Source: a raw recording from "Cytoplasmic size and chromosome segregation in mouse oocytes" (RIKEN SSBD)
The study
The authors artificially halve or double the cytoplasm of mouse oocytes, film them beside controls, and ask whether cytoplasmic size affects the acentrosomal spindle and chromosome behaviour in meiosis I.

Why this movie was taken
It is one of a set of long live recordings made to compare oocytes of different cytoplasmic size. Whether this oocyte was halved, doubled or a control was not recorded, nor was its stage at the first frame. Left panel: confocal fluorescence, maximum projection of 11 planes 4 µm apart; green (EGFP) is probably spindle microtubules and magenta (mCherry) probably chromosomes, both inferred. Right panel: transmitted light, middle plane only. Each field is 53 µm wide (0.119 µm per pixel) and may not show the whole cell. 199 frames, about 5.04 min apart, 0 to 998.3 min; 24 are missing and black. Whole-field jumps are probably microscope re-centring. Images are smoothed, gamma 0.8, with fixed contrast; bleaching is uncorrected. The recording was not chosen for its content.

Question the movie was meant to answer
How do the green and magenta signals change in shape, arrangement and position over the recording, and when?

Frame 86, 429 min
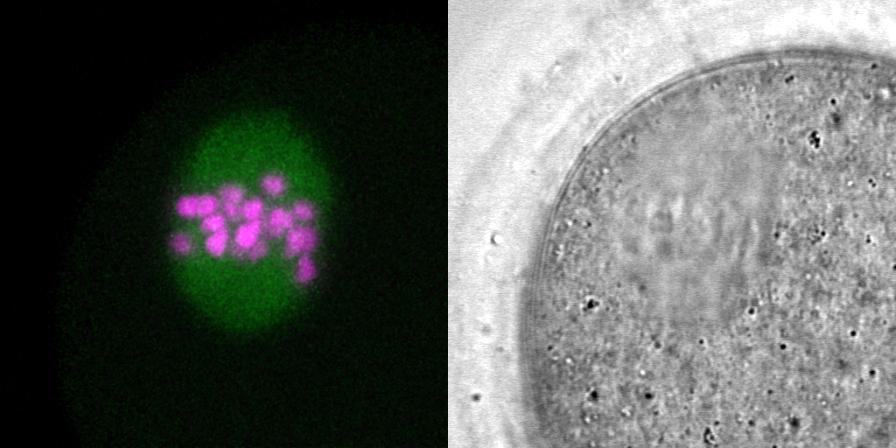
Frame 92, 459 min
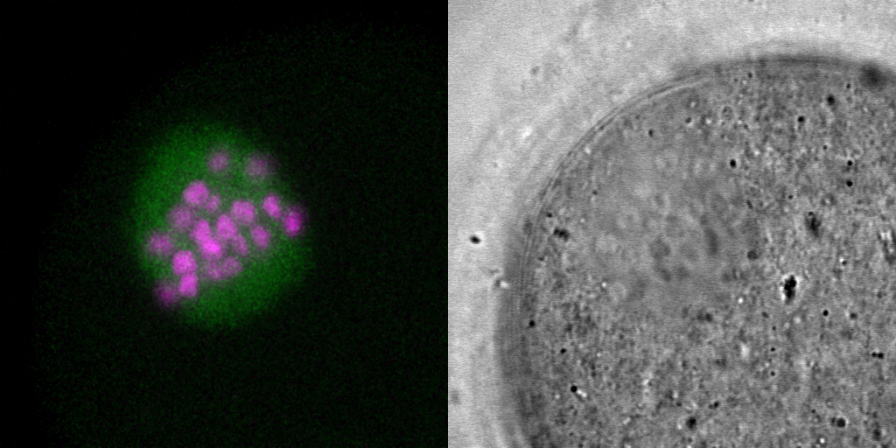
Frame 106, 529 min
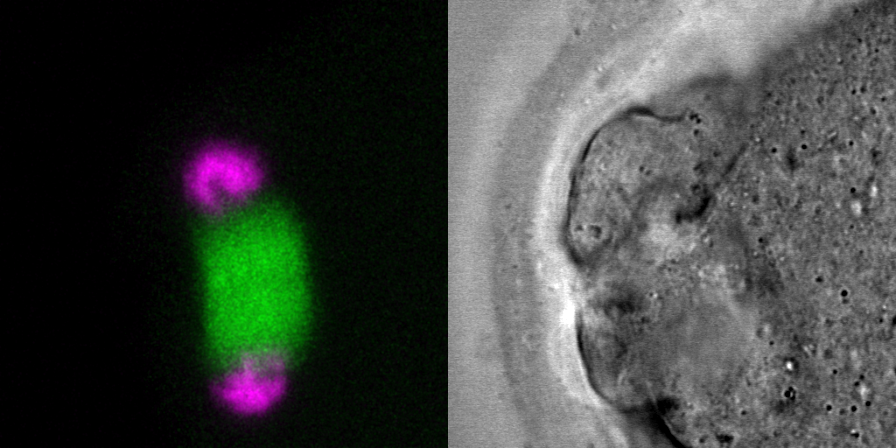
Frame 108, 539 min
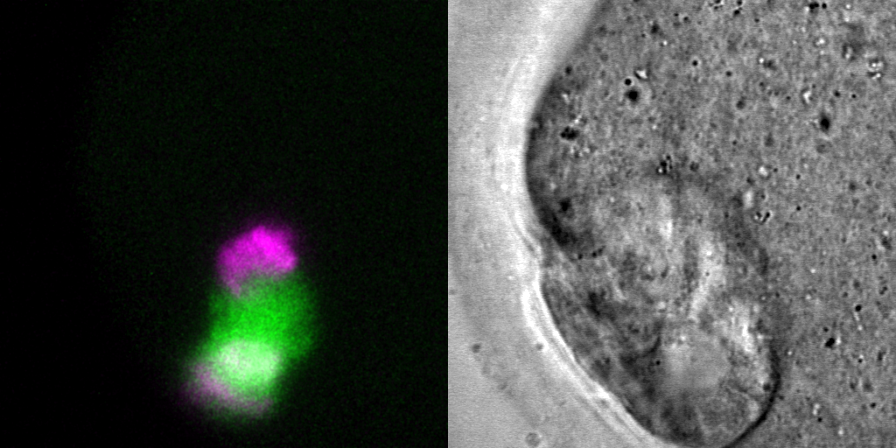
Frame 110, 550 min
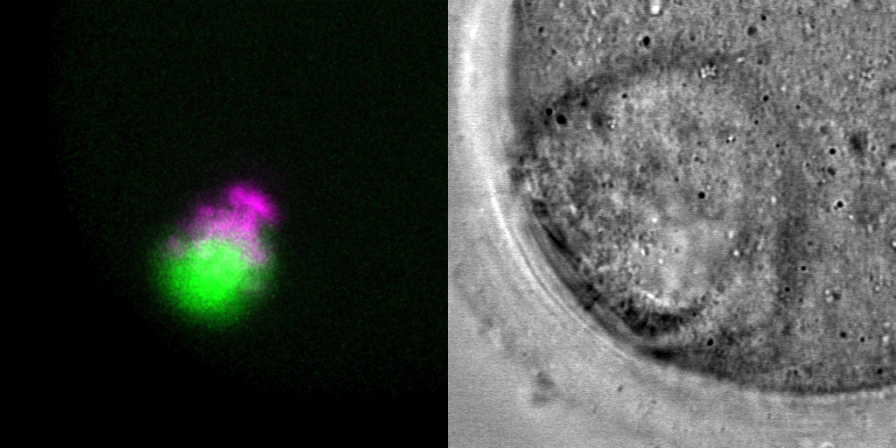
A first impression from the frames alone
The spindle reaches the cortex only just before anaphase, then swings and divides obliquely, leaving a large polar body. Seen: in projection the spindle centre stays about 16 µm from the visible membrane for over three hours. It then moves from 14-15 to 10-11 µm between 459 and 494 min with one pole leading. By 504 min the axis has swung 15-20°, and separation begins by 509 min with the spindle oblique to the cortex. The polar body measures about 28-31 µm. Known: actin-driven migration normally brings one pole to the cortex, and spindle position limits polar body size. Inference: a late arrival or an axis that slipped just before the homologues parted may have left too much cytoplasm on the polar body side. Whole-cell roll could produce part of the apparent approach.

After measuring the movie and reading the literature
Spindle nears egg's edge just before slanted division
In one filmed mouse egg cell the division spindle kept a steady apparent distance from the cell edge for almost four hours, appeared to move about 3-4 µm closer shortly before the chromosomes separated, then turned and divided at a slant, but the small cell it cast off does not measure as oversized.

The measurements that matter most could not be made. There are no z-stacks and no actin signal, and the oocyte's treatment is unknown, so this is one cell in projection and its cause is untested.

What is seen: for nearly four hours the chromosomes stay a median 16.7-16.8 µm from the cell outline. In the 40 min to 499 min the distance falls to 12.9 µm, about twice the largest fall in a like window of the plateau, and at three thresholds. The spindle outline comes within 2-3 µm of the edge but is not seen touching it. The chromosome plate turns until one pole faces the nearest membrane at about 464-489 min, then turns back: 127, 119 and 110 degrees at 494, 499 and 504 min. The green outline agrees on pole-first, but differs by 35-55 degrees at 499-504 min because the spindle looks nearly round. Anaphase is oblique at 509 min, with an indentation on the near side.

What projection could do: the image is a maximum projection, and a 31-33 degree roll at constant depth would give the entire approach while changing the optical slice by only about 2 µm, too little to detect. The outline difference changes in the direction roll predicts. Foreshortening could make part of the swing. I put migration and roll near equal.

Other movies: L43 is flat (13.4 to 13.0 µm) and L19 drifts (13.2 to 11.5 µm over hours), so the step is absent in 2 of 2 measurable cells. L25 may have one (12.3 to 8.0 µm in green), but a touching neighbour makes it insecure. L43 and L19 also divide obliquely in projection, so obliqueness is not special to this cell.

The claimed outcome, a large polar body, is not supported. Hand outlines give about 32 x 24 µm, equivalent diameter 27.5-29.7 µm, or 0.40-0.44 of a 68 µm oocyte. Published controls average 0.41-0.43, with large above 0.50 (PMC7341875). Against this, the later bilobed body is 41 µm long, or 0.60, and it looks bigger than those in the sister movies. It is flattened under a zona that those seem to lack, and volume was not measurable.

The nearest paper opened, PMC6168559, already describes late spindle movement, actin rising before anaphase, non-perpendicular spindles with near-side furrows, and polar body size governed by later protrusion. All that might be left is loss of pole-first alignment around anaphase onset, seen in 1 of 1 cell and not separable from tilt. The full source paper was not available; its abstract does not cover this.

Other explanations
1. Whole-cell or spindle roll in z as the main source of the approach (about 45%). For: a roll of 31-33 degrees at constant depth gives all of it, changing slice radius by only about 2 µm, within fit scatter; projected minus mid-plane outline falls from about 2.5 to 1.4 µm by 504 min; the spindle is foreshortened. A dark rim granule seems to shift relative to the spindle in frames 98-101, but its identity is unproven. Against: nothing decisive; a narrowing projected gap is also what roll predicts. Block-matching was decorrelated (mostly 0.2-0.3), so it is no verdict.
2. Part of the swing is 3D tilt or an unstable axis (about 65%). For: plate and green axes disagree by 35-55 degrees at 499-504 min.
3. Late arrival or oblique anaphase enlarged the polar body (about 10%). For: it is longer than the 20-27 µm bodies elsewhere and its bilobed long axis is 41 µm. Against: width and equivalent diameter are ordinary; it is squashed beneath a visible zona while the others look zona-free; n=1, treatment unknown.
4. Stage re-centring or segmentation error as the whole cause (<5%): distances are within-frame and two channels and three thresholds agree.

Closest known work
Nearest, opened: PMC6168559. Same: untreated mouse oocytes in meiosis I, spindle displaced before and after anaphase onset, non-perpendicular (>10 degrees) spindles furrowing early on the near side, polar body size set by later migration and protrusion. Differs: mean midzone-to-cortex 7.1 µm (non-perpendicular) or 23.8 µm (perpendicular), against about 13 µm projected here; this oocyte's treatment is unknown. Left as possibly new: only a turn from pole-first to oblique around anaphase onset, not described in the passages read.
PMC7341875 (opened). Same: polar body width relative to oocyte diameter, control 40.6-42.8%, large >50%. Differs: enlargement there follows Nampt depletion and slow anaphase movement.
PMC8448345 (not opened, abstract): spindle rotation in meiosis II after fertilisation, towards perpendicular.
PMC6959240 (not opened, abstract): formin-2 in initial spindle migration.

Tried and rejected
Transmitted-light circle fits alone (fail at frame 93 and others). Plate-based axis after frame 101 (two chromosome sets, invalid). Block-matching for roll: decorrelated, no verdict. Spot counts (15-20) did not date anaphase.
L25: my first report called its low values neighbour errors and counted 0 of 3. Rechecked: the green edge gives 12.3 falling to 8.7 and 8.0 µm in the last 10 frames; the transmitted-light test jumps to the neighbouring cell from frame 99 and reads 16 µm, while a few points on the cell's own edge suggest about 9-11 µm. A late approach there is possible and unresolved.
My first report also mixed two angle conventions; corrected here.
An eye estimate that frame 118 is about 34 x 30 µm was replaced by outlines on the sharper frames 119, 123 and 131.

